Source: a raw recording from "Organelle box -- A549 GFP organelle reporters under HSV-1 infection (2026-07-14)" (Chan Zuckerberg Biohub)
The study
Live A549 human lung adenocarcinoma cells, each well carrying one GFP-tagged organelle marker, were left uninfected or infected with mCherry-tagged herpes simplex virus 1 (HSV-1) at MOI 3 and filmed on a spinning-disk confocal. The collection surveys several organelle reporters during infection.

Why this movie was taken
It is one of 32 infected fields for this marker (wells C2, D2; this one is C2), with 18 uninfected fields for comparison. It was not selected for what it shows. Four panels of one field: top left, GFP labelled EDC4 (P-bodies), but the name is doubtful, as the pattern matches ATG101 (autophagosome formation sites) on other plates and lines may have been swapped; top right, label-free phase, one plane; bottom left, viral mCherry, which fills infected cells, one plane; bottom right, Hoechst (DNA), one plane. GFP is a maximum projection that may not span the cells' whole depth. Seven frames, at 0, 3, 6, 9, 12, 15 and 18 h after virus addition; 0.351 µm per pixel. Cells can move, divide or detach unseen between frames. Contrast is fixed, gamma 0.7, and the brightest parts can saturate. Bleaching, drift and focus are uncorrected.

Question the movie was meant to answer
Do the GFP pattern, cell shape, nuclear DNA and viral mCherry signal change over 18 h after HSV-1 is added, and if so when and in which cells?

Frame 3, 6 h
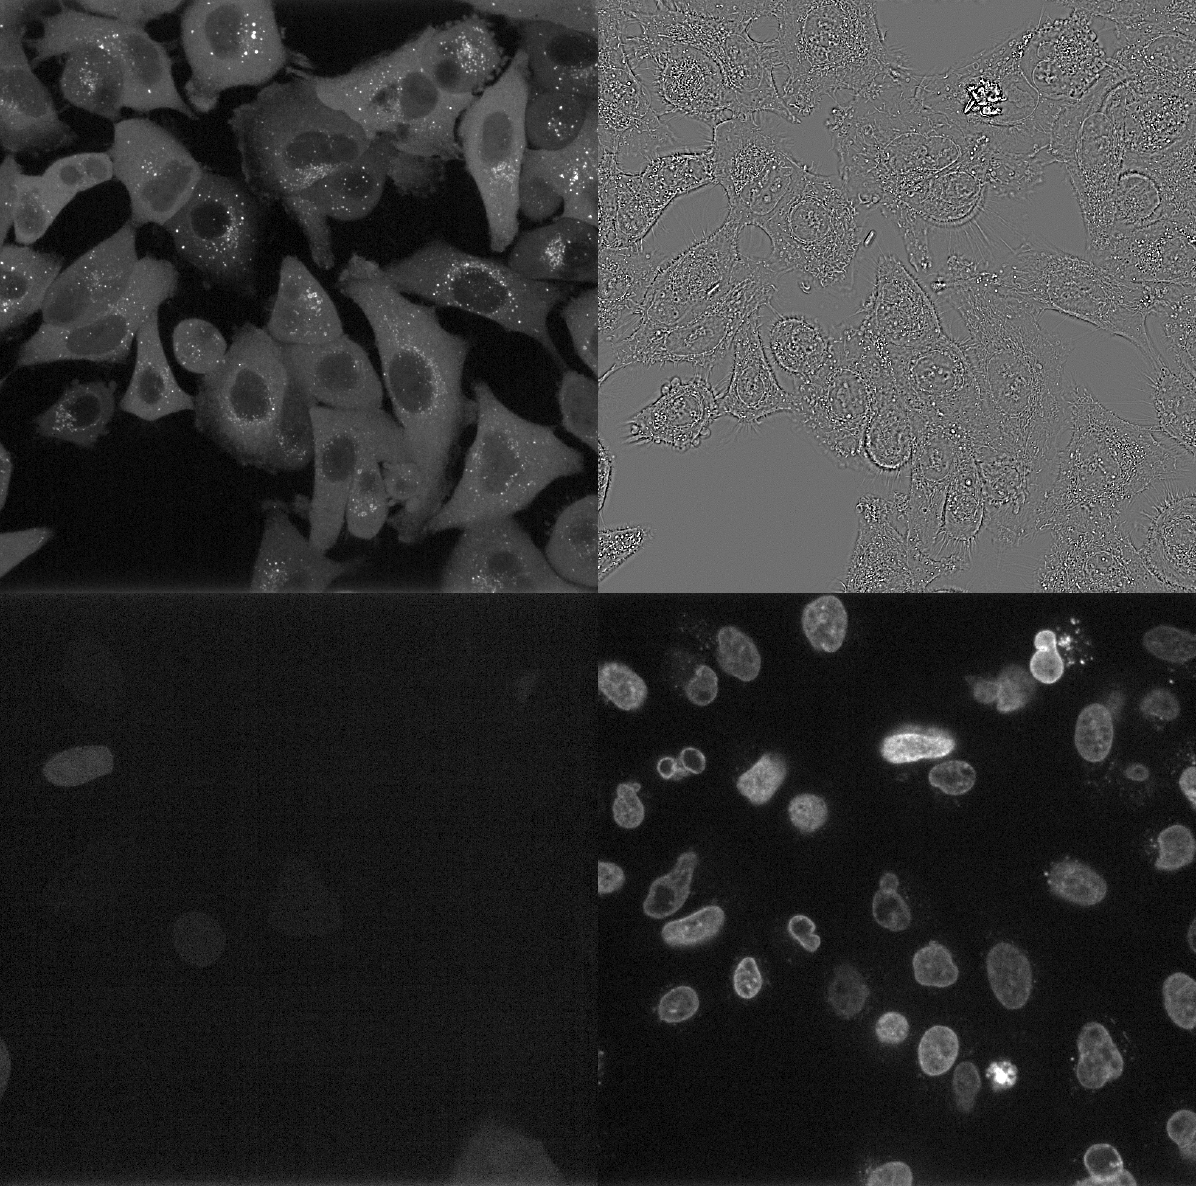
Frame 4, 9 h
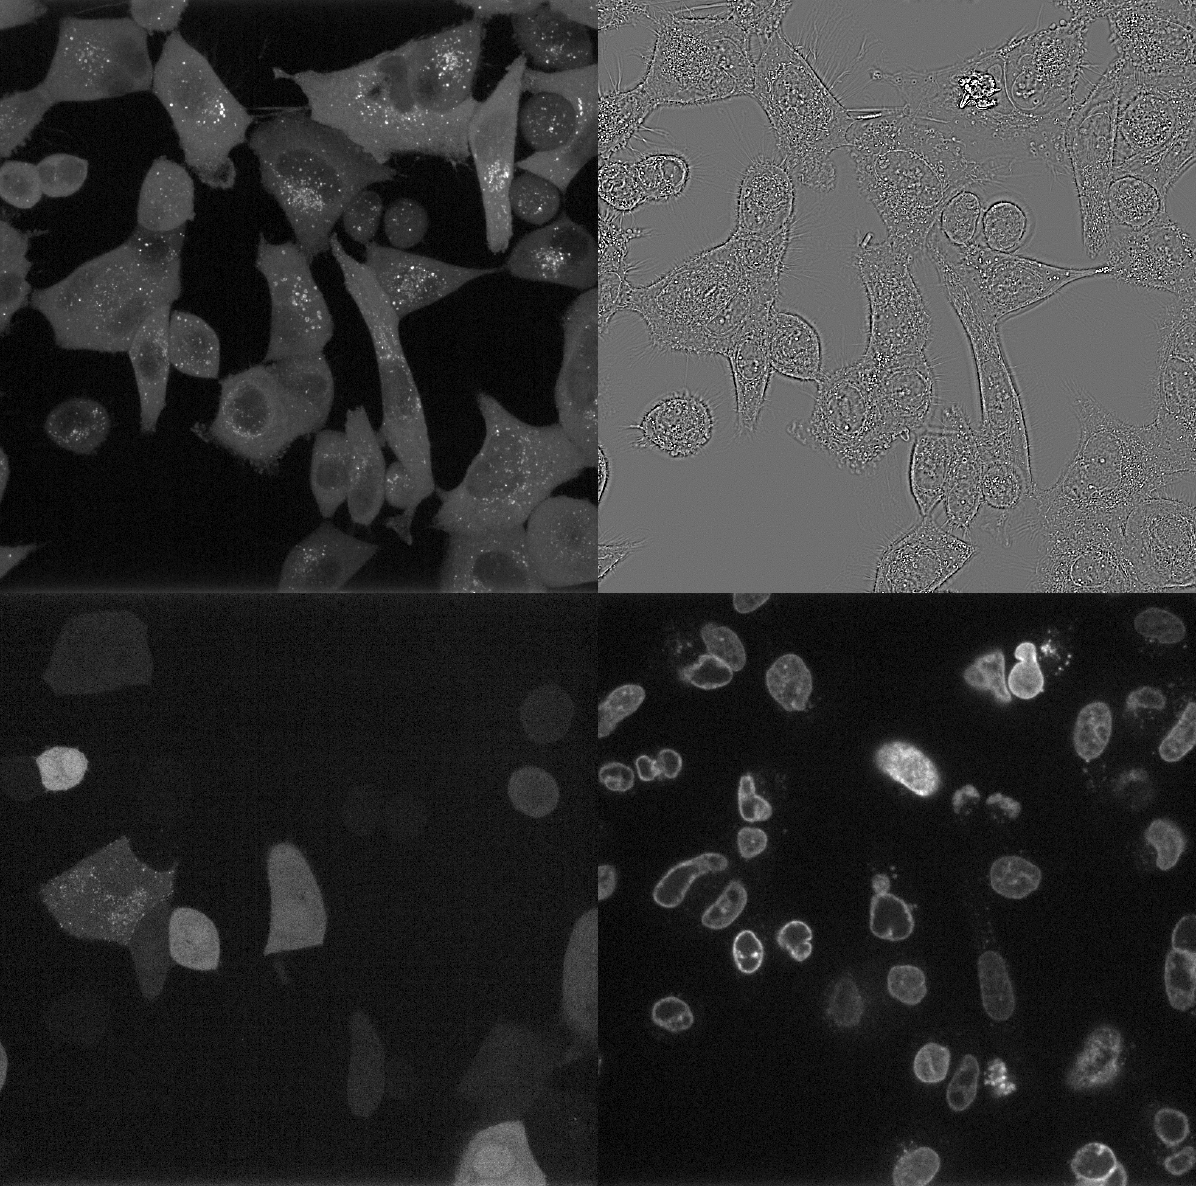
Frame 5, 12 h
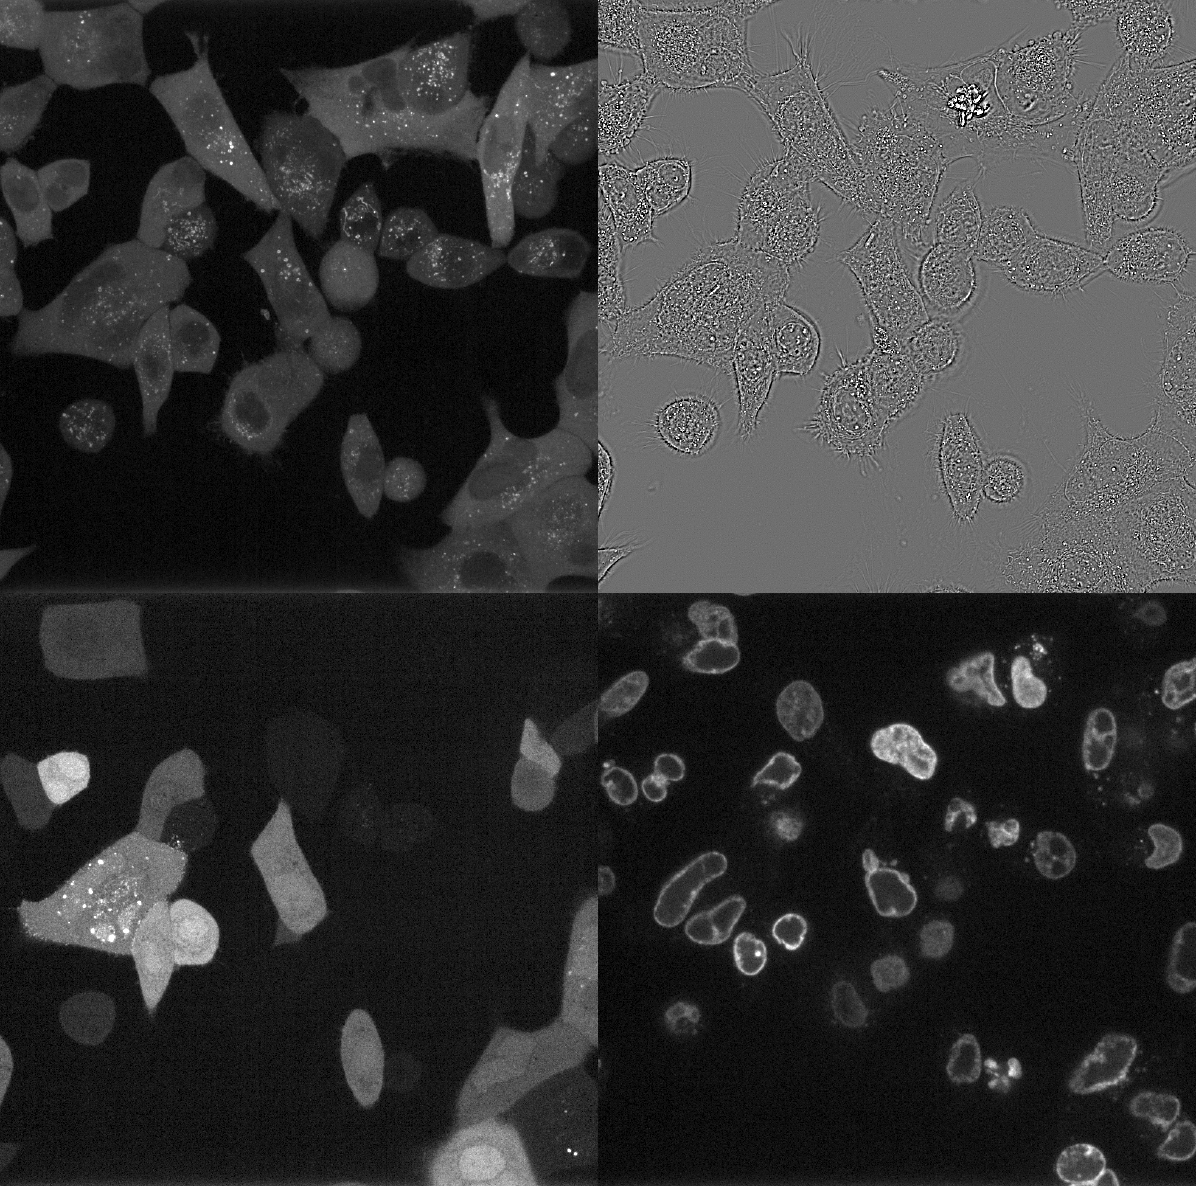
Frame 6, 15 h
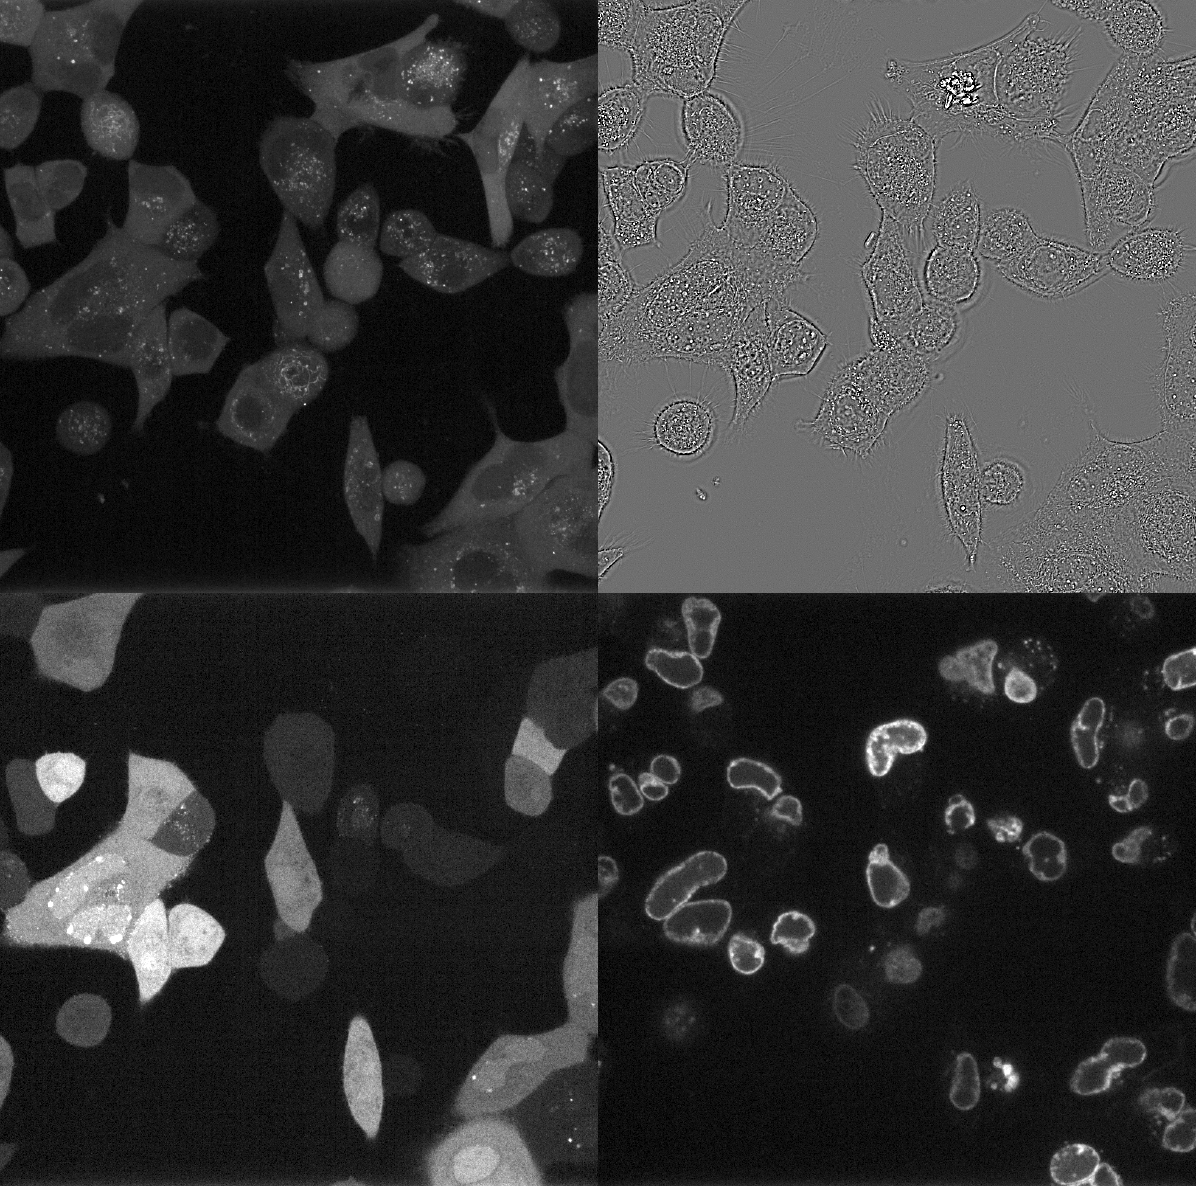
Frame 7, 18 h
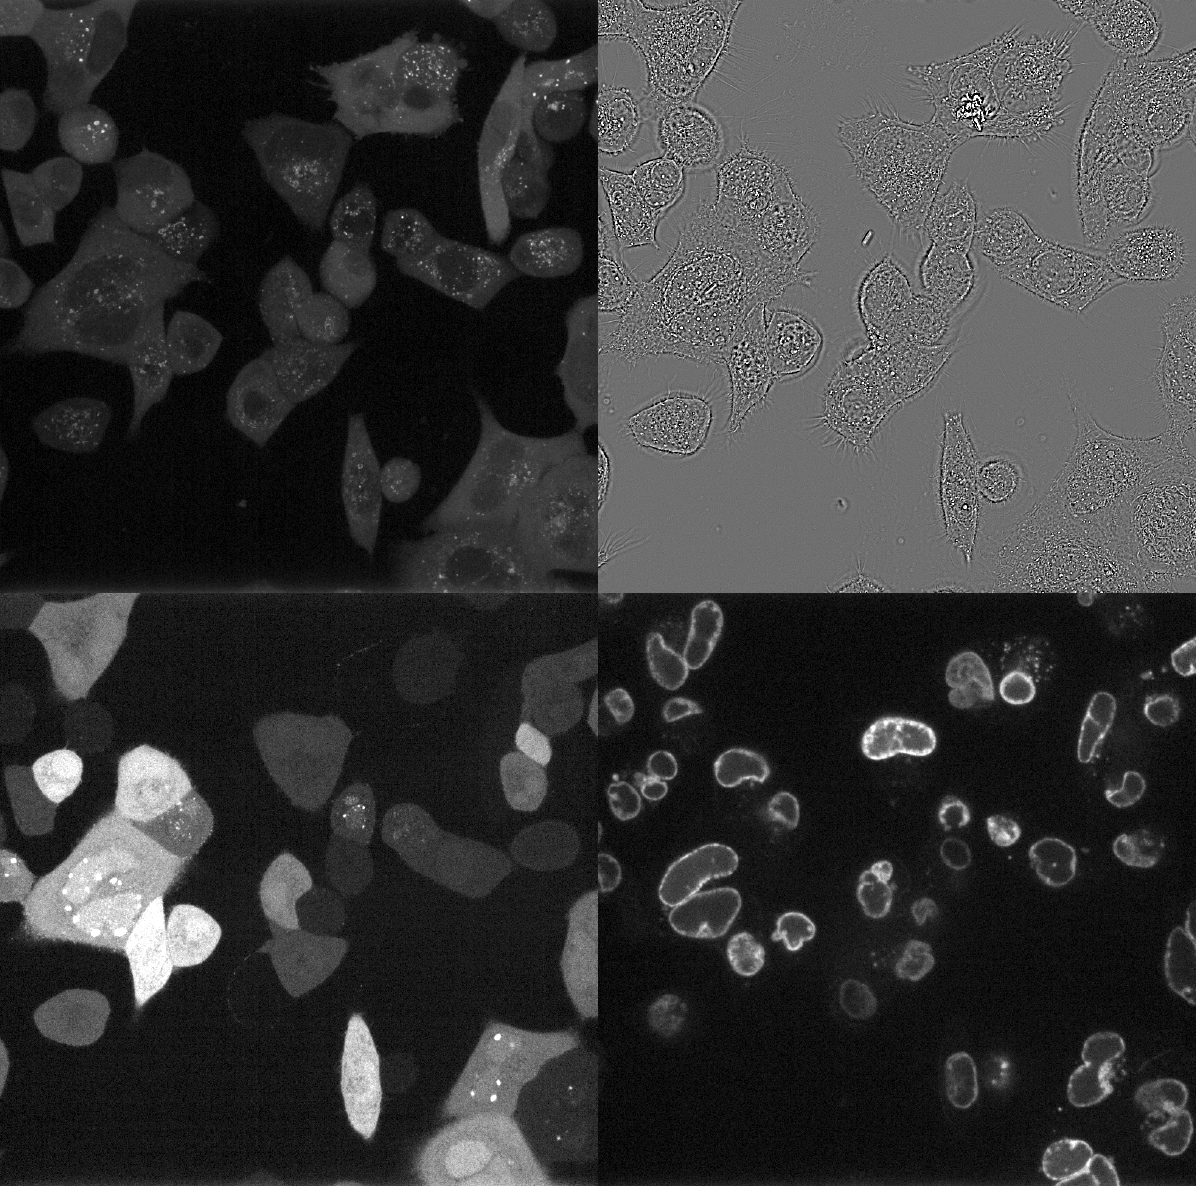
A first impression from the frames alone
Beaded mCherry lines trace the edges of mCherry-negative cells at 18 h. Two thin, curved, dotted mCherry lines, noted as about 20 and 35 µm long, appear only in the last frame and lie on the borders of cells lacking diffuse mCherry. HSV-1 is known to travel along cell processes and to spread at cell edges. Inference: these may be released particles lined up on the margin of an uninfected cell, retraction fibres or migration tracks shed by positive cells, or very thin processes of a positive neighbour. Aligned virus would be a view of secondary infection just before entry.

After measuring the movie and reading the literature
Red viral dots edge two uninfected-looking cells
Eighteen hours after herpes virus was added, rows of faint red dots lay along the edges of two cells that had almost no red viral signal themselves, but we cannot tell virus particles from a very thin arm of an infected neighbour.

First, what is missing: no stain for virions or membrane, no mCherry stack and no faster imaging exist, so the beads cannot be identified as virus. The one test available, whether the gaps between beads are dark, did not separate particles from a thin cell process.

The rows are real. At 18 h two cells with almost no diffuse viral signal carry beaded mCherry along an edge. The rows are about 31 and 17 um long, with net signal 22.8 and 27.7, whereas 600 equivalent traces in controls never exceeded 7.0. The lower row appears again in the overlapping field C_2_15, which is the same cell. Around the upper cell, 7 of 9 spots lie within 3 px of the GFP edge. For the dim lower cell that test failed on its threshold, and the earlier, lower threshold puts its listed beads within 3 px.

They are rare. Both dark nuclear objects in the main field belong to cells with a row, but none of 11 in two D2 fields do, and a third dim main-field cell by eye has none. The claim covers two cells in one well.

The likely source is an infected neighbour. The lower row begins at its tapered tip, and the upper has a faint tail towards another positive cell. This partly meets the first reader's own refutation, a link to a positive cell. Signal between beads in the main field is slightly above every control trace, and true positive processes in D_2_9 look equally patchy. In C_2_15 the gaps reach background.

For particles, D_2_2 offers indirect help: puncta outline the nucleus of one mCherry-dark cell (12 of 28 and 10 of 21 spots near the rim, against 13% of area), and a cell there is diffusely red by the last frame. Fusion or spots of the neighbour may contribute.

I put particles at the margin, alone or on a process, at about 45%, and a process without free virus at about 40%. That the rows precede entry is not shown: no later frame exists, and the lower nucleus already has a rim-like DNA pattern.

Single-plane imaging cannot invent the row but could make a wavy process look beaded. The nearest opened paper, PMC10883806, reports HSV-1 particles at cell edges and passing to uninfected cells. What remains new is only a spaced row on the recipient's edge, without an independent repeat.

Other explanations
1. A very thin, varicose process or lamella of the positive neighbour along the edge, without free virus: about 40%. For: lower arc begins at a positive tip; upper has a faint tail; signal between beads in the main arcs exceeds all control traces; genuine processes in D_2_9 are as patchy (10th percentile/mean 0.08 and 0.17, against 0.11 and 0.13 for the arcs). Against: lower-arc gaps reach background in C_2_15; D_2_2's process at 15 h is far more continuous (0.55), though 0.21 at 12 h.
2. Retraction fibres or migration tracks: about 8%. For: the lower neighbour changed shape between 15 and 18 h. Against: phase fibres point outward while arcs follow the edge, and only one substrate spot was found in frame 7.
3. The cell's own early viral protein at its margin: about 5%. For: rim-like Hoechst in the lower nucleus from 12 h, and a small diffuse red excess (6.5 and 2.8; controls 0.8 and 4.1). Against: one-sided, starting at the neighbour.
4. Noise, bleed-through or edge artefact: about 2%. Against: 600 null traces and the second image.

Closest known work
Nearest: PMC10883806 (opened in passages). Same: HSV-1 particles accumulate at cell periphery, protrusions and contacts; its Fig. 10 caption, not viewed, describes a cluster passing from an infected to an uninfected cell, and the text a thin projection at about 14 h with the recipient positive about 4 h later. Differs: Vero cells, labelled particles, imaging every 60 s; clusters or a bolus in the passages read. Left as new: only the spaced row along the recipient's free edge, in two cells.
PMC10456791 (opened): HSV-1 proteins in nanotubes between cells. Differs: fixed HCEC and Vero cells at 24 h; bridges, not edge arcs.
PMC10704452 (review, opened in passages): HSV surfing on filopodia. Differs: entry along filopodia.
PMC8704396 and PMC10718459 (not opened; search abstracts): capsids at nuclear pores, relevant to the D_2_2 by-find.

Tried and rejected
My first statement that signal falls to background between beads was too strong: against matched null traces, the main arcs keep a small excess in the gaps. The gap test cannot separate particles from processes. The lower-cell edge test in a check is invalid (mask threshold too high), so no p value is claimed there. The contour score missed the lower arc and scored halos of bright cells; it only shows that controls are empty (max 17 in 3,677 segments). Spot counts within 3 px of GFP edges in main were 0,0,0,0,2,3,8 and 0 throughout in controls; the final D2 frames had only 2 and 1. A check counts nuclear objects, not clean cells. Smoothed red in the lower patch agrees only moderately between the two overlapping fields (r=0.59), so bead-by-bead persistence is not claimed.
Imaging: mCherry is one plane, not a projection or average, so these cannot have made the arc; but one plane cutting a wavy process could make it look beaded. GFP is a maximum projection, so its edge may come from another height and contact in z is unproven. Reduced size and gamma affect bead width and contrast, not presence.

